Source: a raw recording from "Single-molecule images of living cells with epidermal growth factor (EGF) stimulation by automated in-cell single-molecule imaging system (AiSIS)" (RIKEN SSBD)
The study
An automated microscope images single molecules in living cells across a 96-well plate. In the group's paper on the system, serum-starved CHO-K1 (Chinese hamster ovary) cells expressing human EGFR-GFP were found, focused and imaged automatically, and a robot added EGF (up to 60 nM) or mock solution. Label and optics here are inferred from that paper.

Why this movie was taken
It is one of a one-day series with one short movie per well from the inner 60 wells (33 available), made to record the receptor in many wells. This well's treatment (EGF dose or mock) and time since addition are unknown; no addition is recorded during the movie. Grey is EGFR-GFP in the basal plasma membrane, seen by TIRF with 488 nm light. A spot can be one receptor, a cluster or unresolved neighbours. One field, 37 µm across (0.072 µm per pixel); 100 consecutive frames 33 ms apart, 0 to 3.3 s. The deposit was scaled to 8 bits, so brightness cannot be compared between movies and the brightest spots may be clipped. Frames were lightly smoothed and shown at one fixed contrast, without time binning or photobleaching correction.

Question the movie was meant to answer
How are EGFR-GFP spots distributed on the basal membrane, and how, if at all, do their positions, number and brightness change over 3.3 s?

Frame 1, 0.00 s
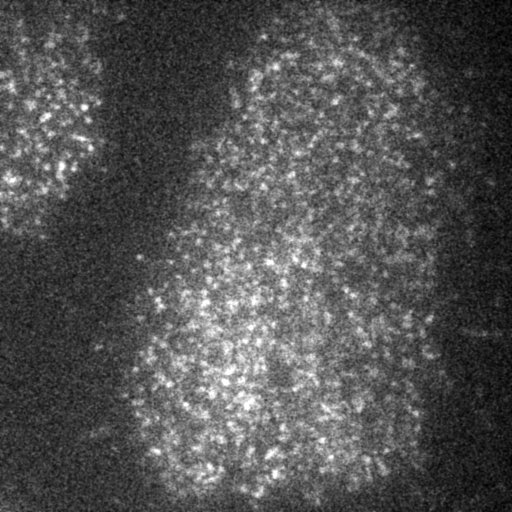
The EGF receptor is a single-pass membrane tyrosine kinase, seen here as EGFR-GFP in the basal membrane of CHO-K1 cells, which have little or no EGFR of their own. In other work, receptors diffuse as a mixture of monomers and some preformed dimers. EGF binding stabilises dimers, the kinases trans-phosphorylate the tails, and receptors then slow, cluster, recruit adaptors such as Grb2 and enter clathrin-coated pits within minutes. Over 3.3 s the movie can test only the fast part of this, namely how mobile and how clustered the receptors are.

At this moment receptors cover the whole adherent footprint of one large cell and part of a neighbour, while the bare glass between them is nearly empty. Hundreds of diffraction-limited spots sit on a hazy background, probably unresolved or fast-moving receptors plus some out-of-focus fluorescence. Spots differ in brightness, which fits a mix of single receptors, small clusters and chance overlaps. The signal is stronger in one half of the large cell, perhaps from closer contact with the glass or from more receptor there. A few elongated spots near its margin may be receptors on small membrane folds or merged neighbours. On the side away from the neighbour, a thin line of receptors already runs out over the glass, probably along a filopodium or retraction fibre. One frame cannot show mobility, nor whether EGF is bound.

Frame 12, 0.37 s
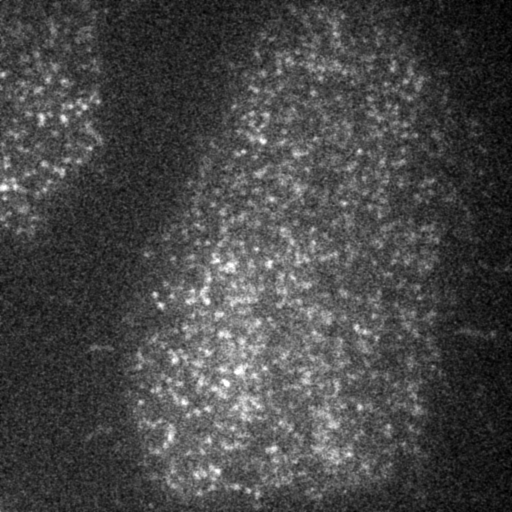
The receptors are mostly mobile: within 0.37 s the fine pattern of EGFR-GFP spots has largely rearranged in both cells, while the cell outlines and the receptor-rich half of the large cell stay put. In other work EGFR diffuses at roughly 0.1-0.4 µm²/s in resting CHO cells (PMC6650801), which would carry a receptor about half a micrometre in this time. In so dense a field, that is enough to lose most identities between these two moments.

A minority are already held. Only about 6% of the brighter spots keep a peak within 0.15 µm through the interval, but chance would give about 0.1%. One bright spot in the receptor-rich half and another in the dimmer half each stay within about 0.1-0.2 µm, the second briefly joined by a close neighbour. They are probably clusters or receptors held by the cortex or a coated pit. Held spots alone do not show that EGF is bound.

Signal falls by roughly a fifth in both cells, most likely by GFP bleaching, as endocytosis is too slow to do this. Faint thin lines beyond the large cell's margin suggest receptors on filopodia or retraction fibres.

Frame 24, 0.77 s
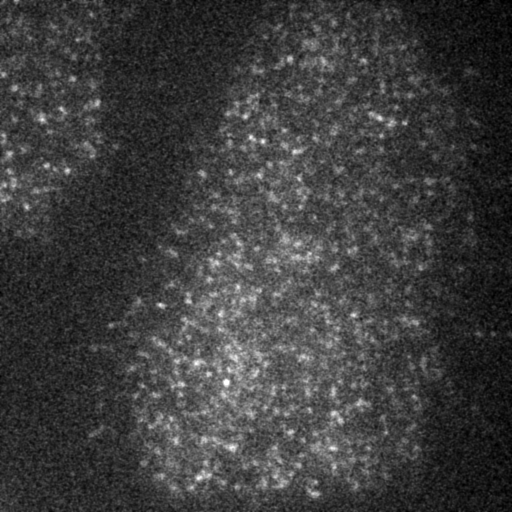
The receptors now clearly separate into a mobile majority and a small, tightly held minority. Most EGFR-GFP spots in both cells rearrange again over 0.4 s. One bright spot in the receptor-rich half of the large cell, however, stays within about 0.1 µm throughout, whereas free diffusion at 0.1-0.3 µm²/s would carry it about half a micrometre. The bright spot in the dimmer half is held as tightly, and so is a third near the large cell's margin, so the trapping sites are scattered rather than confined to the receptor-rich region. The unbroken presence of these spots makes chance replacement unlikely for them. They may be clusters caught in coated pits or tethered to the cortex, but unliganded receptors can be confined as well, so EGF binding remains unproven.

The spots and haze lose about another fifth of their signal in both cells, in similar proportion in both halves of the large cell, while the footprints stay put. This fits continued GFP bleaching rather than receptor loss. The held spots stand out more as their surroundings fade, perhaps because each carries several GFPs. A bright neighbour beside the one in the receptor-rich half disappears, by bleaching or by moving away.

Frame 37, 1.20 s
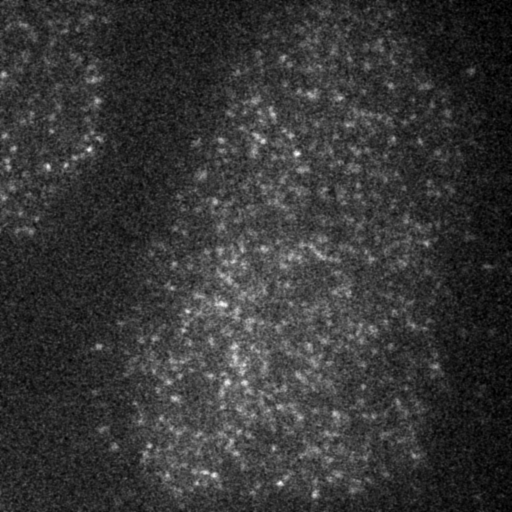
Most receptors keep diffusing, while the held ones show two behaviours: steady occupation with flicker, and abrupt loss. Over 0.43 s the EGFR-GFP pattern reshuffles again in both cells, but the long-held spots in the receptor-rich and dimmer halves of the large cell do not move measurably. The first flickers by some 10-20%, with no clear lasting loss, which fits a cluster whose GFPs blink while passing receptors briefly add light.

The held spot near that cell's margin stays fixed until 1.07 s, halves at 1.10 s and is gone by 1.13 s. Such abrupt loss without visible drift suggests bleaching of the last GFP, though release into the mobile pool is possible. Meanwhile another spot, in the dimmer half, stays put from 1.07 to 1.20 s, a newly occupied trapping site.

In the neighbour, receptors now outline the margin as a scalloped row of spots, and a band just inside the edge is brighter than the membrane further in. Receptors may be held longer at the edge, or unbleached ones may be diffusing in from the upper membrane. Overall signal fades further while both footprints hold, again favouring bleaching.

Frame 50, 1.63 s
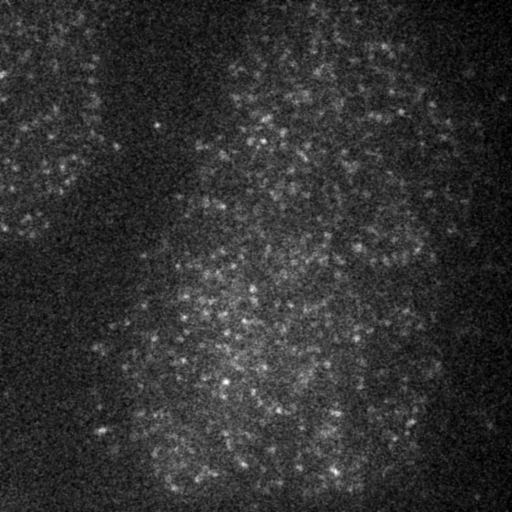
The held receptors persist with little net loss while most of the pool keeps diffusing and fading. The long-held spot in the receptor-rich half stays within about 0.1 µm throughout, varying by up to about a quarter but repeatedly recovering. Bleaching alone cannot explain such recoveries, so GFP blinking or passing receptors joining or overlapping are more likely. The long-held spot in the dimmer half also stays, whereas the site first occupied there at 1.07 s loses most of its light by about 1.40 s. Two new spots settle near the large cell's end, one fixed from 1.27 s and one from about 1.4 s, supporting scattered trapping sites.

On the bare glass, a spot switches on at about 1.4 s nearly 4 µm from the neighbour and stays fixed to 1.63 s. It could be a receptor on an unseen thin protrusion, or GFP-bearing material that landed on the glass. Individual spots in the row along the neighbour's margin change, yet the row itself is still recognisable and the edge keeps its signal better than the membrane just inside. Edge retention or supply there thus remains plausible. Both footprints hold as the haze dims, consistent with continued bleaching. None of this reveals whether EGF is bound.

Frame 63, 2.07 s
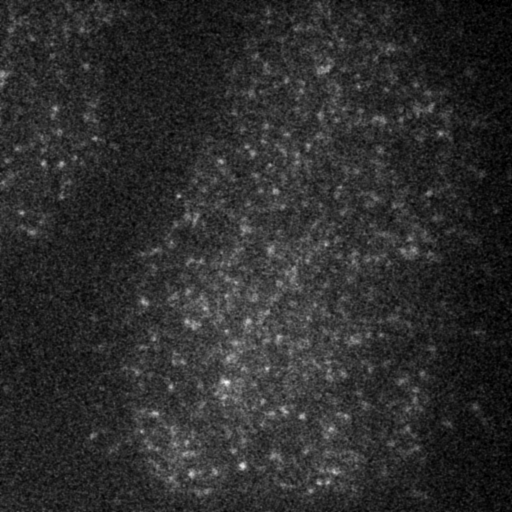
The receptor pool stays mostly mobile, and the held sites now show both stepwise loss and re-use. The EGFR-GFP pattern reshuffles again in both cells, and a loose group of bright spots in the large cell's dimmer half disperses after 1.77 s. The long-held spot in that half, fixed since the start, drops to about half at 1.77 s, is lost at 2.00 s and reappears at the same place at 2.07 s. Stepwise loss fits a few GFPs bleaching or blinking at one site, and the return fits a GFP recovering from a dark state or another receptor entering the trap.

The long-held spot in the receptor-rich half dims around 1.73-1.83 s, then brightens at the same place by 1.93 s, which again favours blinking or passing receptors over bleaching alone. One of the spots near that cell's end keeps its position throughout. Shorter holds appear elsewhere: from 1.87 s one spot in the dimmer half stays within about 0.2 µm while fluctuating, and a patch near the far margin persists but changes shape, perhaps several receptors sharing a confined zone.

The spot on bare glass stays bright to 1.67 s and is gone by 1.73 s. Its abrupt loss fits bleaching of one or very few GFPs, or detachment. Footprints hold as signal falls, so receptor loss remains unsupported and EGF binding undetermined.

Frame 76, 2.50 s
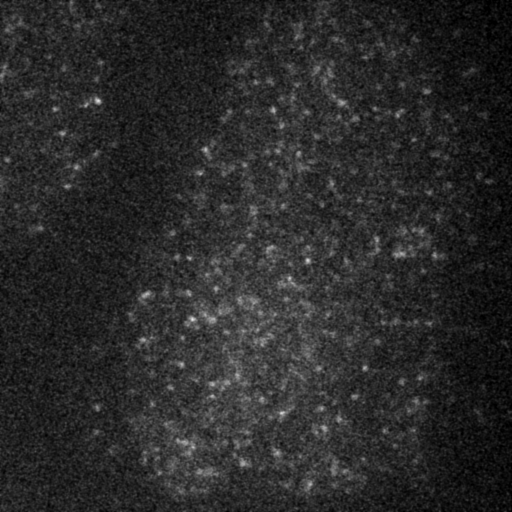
Held sites lose signal or empty while the mobile majority reshuffles again in both cells. The long-held spot in the receptor-rich half is bright to 2.13 s. At 2.17-2.27 s it weakens while a second peak lies 0.3-0.5 µm away, then it is briefly near full strength at 2.33 s before falling to a weak remnant at the same site by 2.50 s. A passing receptor probably lay beside or joined it, and the later fall could be bleaching, blinking or partial escape. The site in the dimmer half empties by 2.40 s. At the neighbour's margin a spot that vanished at 2.07-2.17 s is back within 0.15 µm from 2.20 s, so one site was re-occupied or its GFPs blinked.

A dimmer spot near the first keeps within about 0.1 µm for much of the interval. The one near the cell's end holds to about 2.2 s, then is displaced by up to about 0.4 µm, so its hold is loosening. An elongated spot at the margin shifts about 0.4 µm and splits into two or three peaks at 2.30-2.37 s, so it is several receptors. Near the far margin, the shape-changing patch becomes a loose group 2-3 µm across, probably receptors sharing a fold or a confined zone. From about 2.2 s a row of spots almost 4 µm long points toward that margin and keeps its line while its beads change, suggesting receptors on a membrane ridge or fibre.

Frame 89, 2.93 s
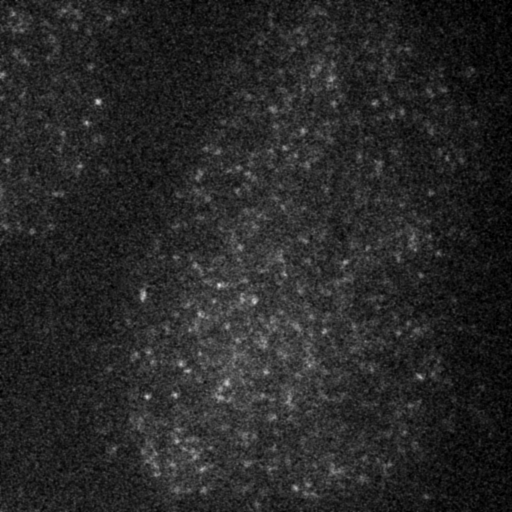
The receptor pool keeps the same division of mobile majority and scattered held minority. Most EGFR-GFP spots rearrange again, but the one at the neighbour's margin, part of a close pair until about 2.67 s, then persists alone and stays within about 0.1 µm. In the large cell's receptor-rich half, a bright spot holds similarly from 2.63 s, with a fluctuating partner beside it. Another fades around 2.80-2.87 s and is back at its site by 2.93 s, again suggesting blinking or re-occupation of one trap. The long-held site in that half stays occupied for much of the interval, flickering at roughly half its earlier strength, so it has not been emptied.

The elongated marginal spot opens into three peaks spread over 0.7-0.9 µm around 2.70-2.87 s, then gathers into one by 2.93 s. It is thus probably several receptors moving within one small confined zone or fold, rather than one loosely held particle. The far-margin group fades but remains richer than the membrane around it. The row of spots seen at 2.50 s is gone by about 2.67 s, after lasting some 0.4 s; receptors moved off it, bleached, or the ridge was short-lived. Fixed footprints and falling signal still fit bleaching.

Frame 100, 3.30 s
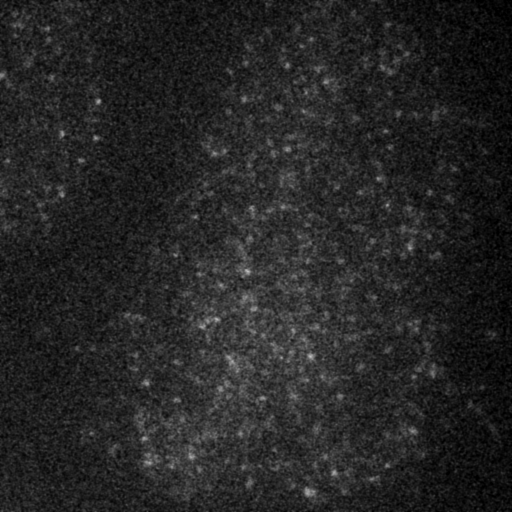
The receptors end the movie as they began, with a mobile majority and scattered sites that hold receptors, a few of them for more than a second. Most EGFR-GFP spots rearrange again, but the one at the neighbour's margin stays within about 0.1 µm throughout, now continuously held for about 1.1 s and ending dimmer. A second spot in that cell returns at 3.03 s to a site occupied earlier and holds to the end, another sign of re-use or blinking. Near the large cell's end a spot holds loosely from 3.03 s, and a bright flash about 0.4 µm away at 3.20-3.23 s is probably a passing or briefly gathered receptor rather than a new hold.

The elongated marginal spot collapses to a faint point after 2.97 s, flickers back at its site at 3.10-3.20 s and is gone by 3.23 s, which fits a few confined GFPs blinking and bleaching, though escape is possible.

A thin line beyond the large cell's margin, faintly present through the movie, becomes clearer at about 3.2 s, supporting receptors on an existing filopodium or retraction fibre rather than new growth. Over the whole movie, fading within fixed footprints best fits bleaching. No steady build-up of clusters appears, but 3.3 s is too short to exclude EGF action.

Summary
EGFR is a membrane receptor kinase. In other work it diffuses as monomers and some dimers; EGF favours active dimers, which then slow, cluster and enter coated pits over minutes. This movie samples only the fast receptor motion. At 0 s, EGFR-GFP covers the attached membrane of one large cell and part of a neighbour, with more signal in one half of the large cell. By 0.37 s most of the spot pattern has rearranged, and it keeps doing so to 3.30 s, so most resolved receptors are probably mobile. A minority are held: about 3-8% of the brighter spots keep a peak within 0.15 µm for 0.4 s, against about 0.1% by chance. One spot in the receptor-rich half stays within about 0.1-0.2 µm from 0 to 2.13 s and flickers more weakly at the same site to about 3.0 s. Another in the dimmer half holds from 0 to about 1.93 s and reappears at 2.07-2.37 s. A site at the neighbour's margin is occupied for most of the movie. Elsewhere EGFR has been seen to alternate between free, confined and immobile states lasting about half to one second (PMC4648588), so these sites are long-lived. Spots and haze fade while both footprints stay put, best explained by GFP bleaching.

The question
The movie answers this partly. EGFR-GFP spots are scattered densely but unevenly over both footprints, with a sparse fringe on thin lines beyond the large cell. Most positions change between 0 and 0.77 s and again in later frames, while a few persist, notably the bright spot seen at both 0.77 and 1.63 s. Visible spots become fewer, and mean signal falls to a little over a third in the large cell and under a third in the neighbour by 3.30 s, probably by bleaching, though individual spots also brighten or flicker. No steady build-up of clusters is seen, but bleaching could mask one. Successive frames share part of their noise, so one-frame changes are unreliable. Dense, unresolved spots prevent trustworthy diffusion rates or receptor counts, and the unknown treatment means neither EGF binding nor its effect can be judged.

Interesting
1. Some membrane sites are occupied repeatedly. At one point on the neighbour's margin EGFR-GFP is lost or weakens at about 0.17, 0.93 and 2.07-2.17 s and returns within 0.15 µm each time. This could be a coated pit or cortical trap that refills, or one cluster blinking. Confidence is high for the repeated signal, low for the cause. Sparse labelling with a long-lived dye, plus a clathrin or actin marker, would test it.

2. Receptor signal outlasts bleaching in some places. The neighbour's edge goes from dimmer than the membrane just inside it to about 1.5 times brighter, and a loose group 2-3 µm across near the large cell's far margin goes from about 1.1 to 1.4-1.6 times its surroundings. Held receptors, folds, closer contact, or unbleached receptors arriving from the upper membrane could do this. Confidence is moderate that it exists, low on cause. A general membrane dye, actin disruption and recovery after local bleaching would separate these.

3. Receptors probably occupy thin protrusions. A fringe of thin lines beyond the large cell's margin is present from the first frames to the last, with one line visible at 0 s and another clearest near 3.2 s. A patch about 2 µm outside the opposite margin recurs, brightest near 1.6 s. Confidence is moderate to high for the fringe. Membrane and actin labels would test this, and longer tracking with known EGF would show whether receptors travel along protrusions, as reported elsewhere.

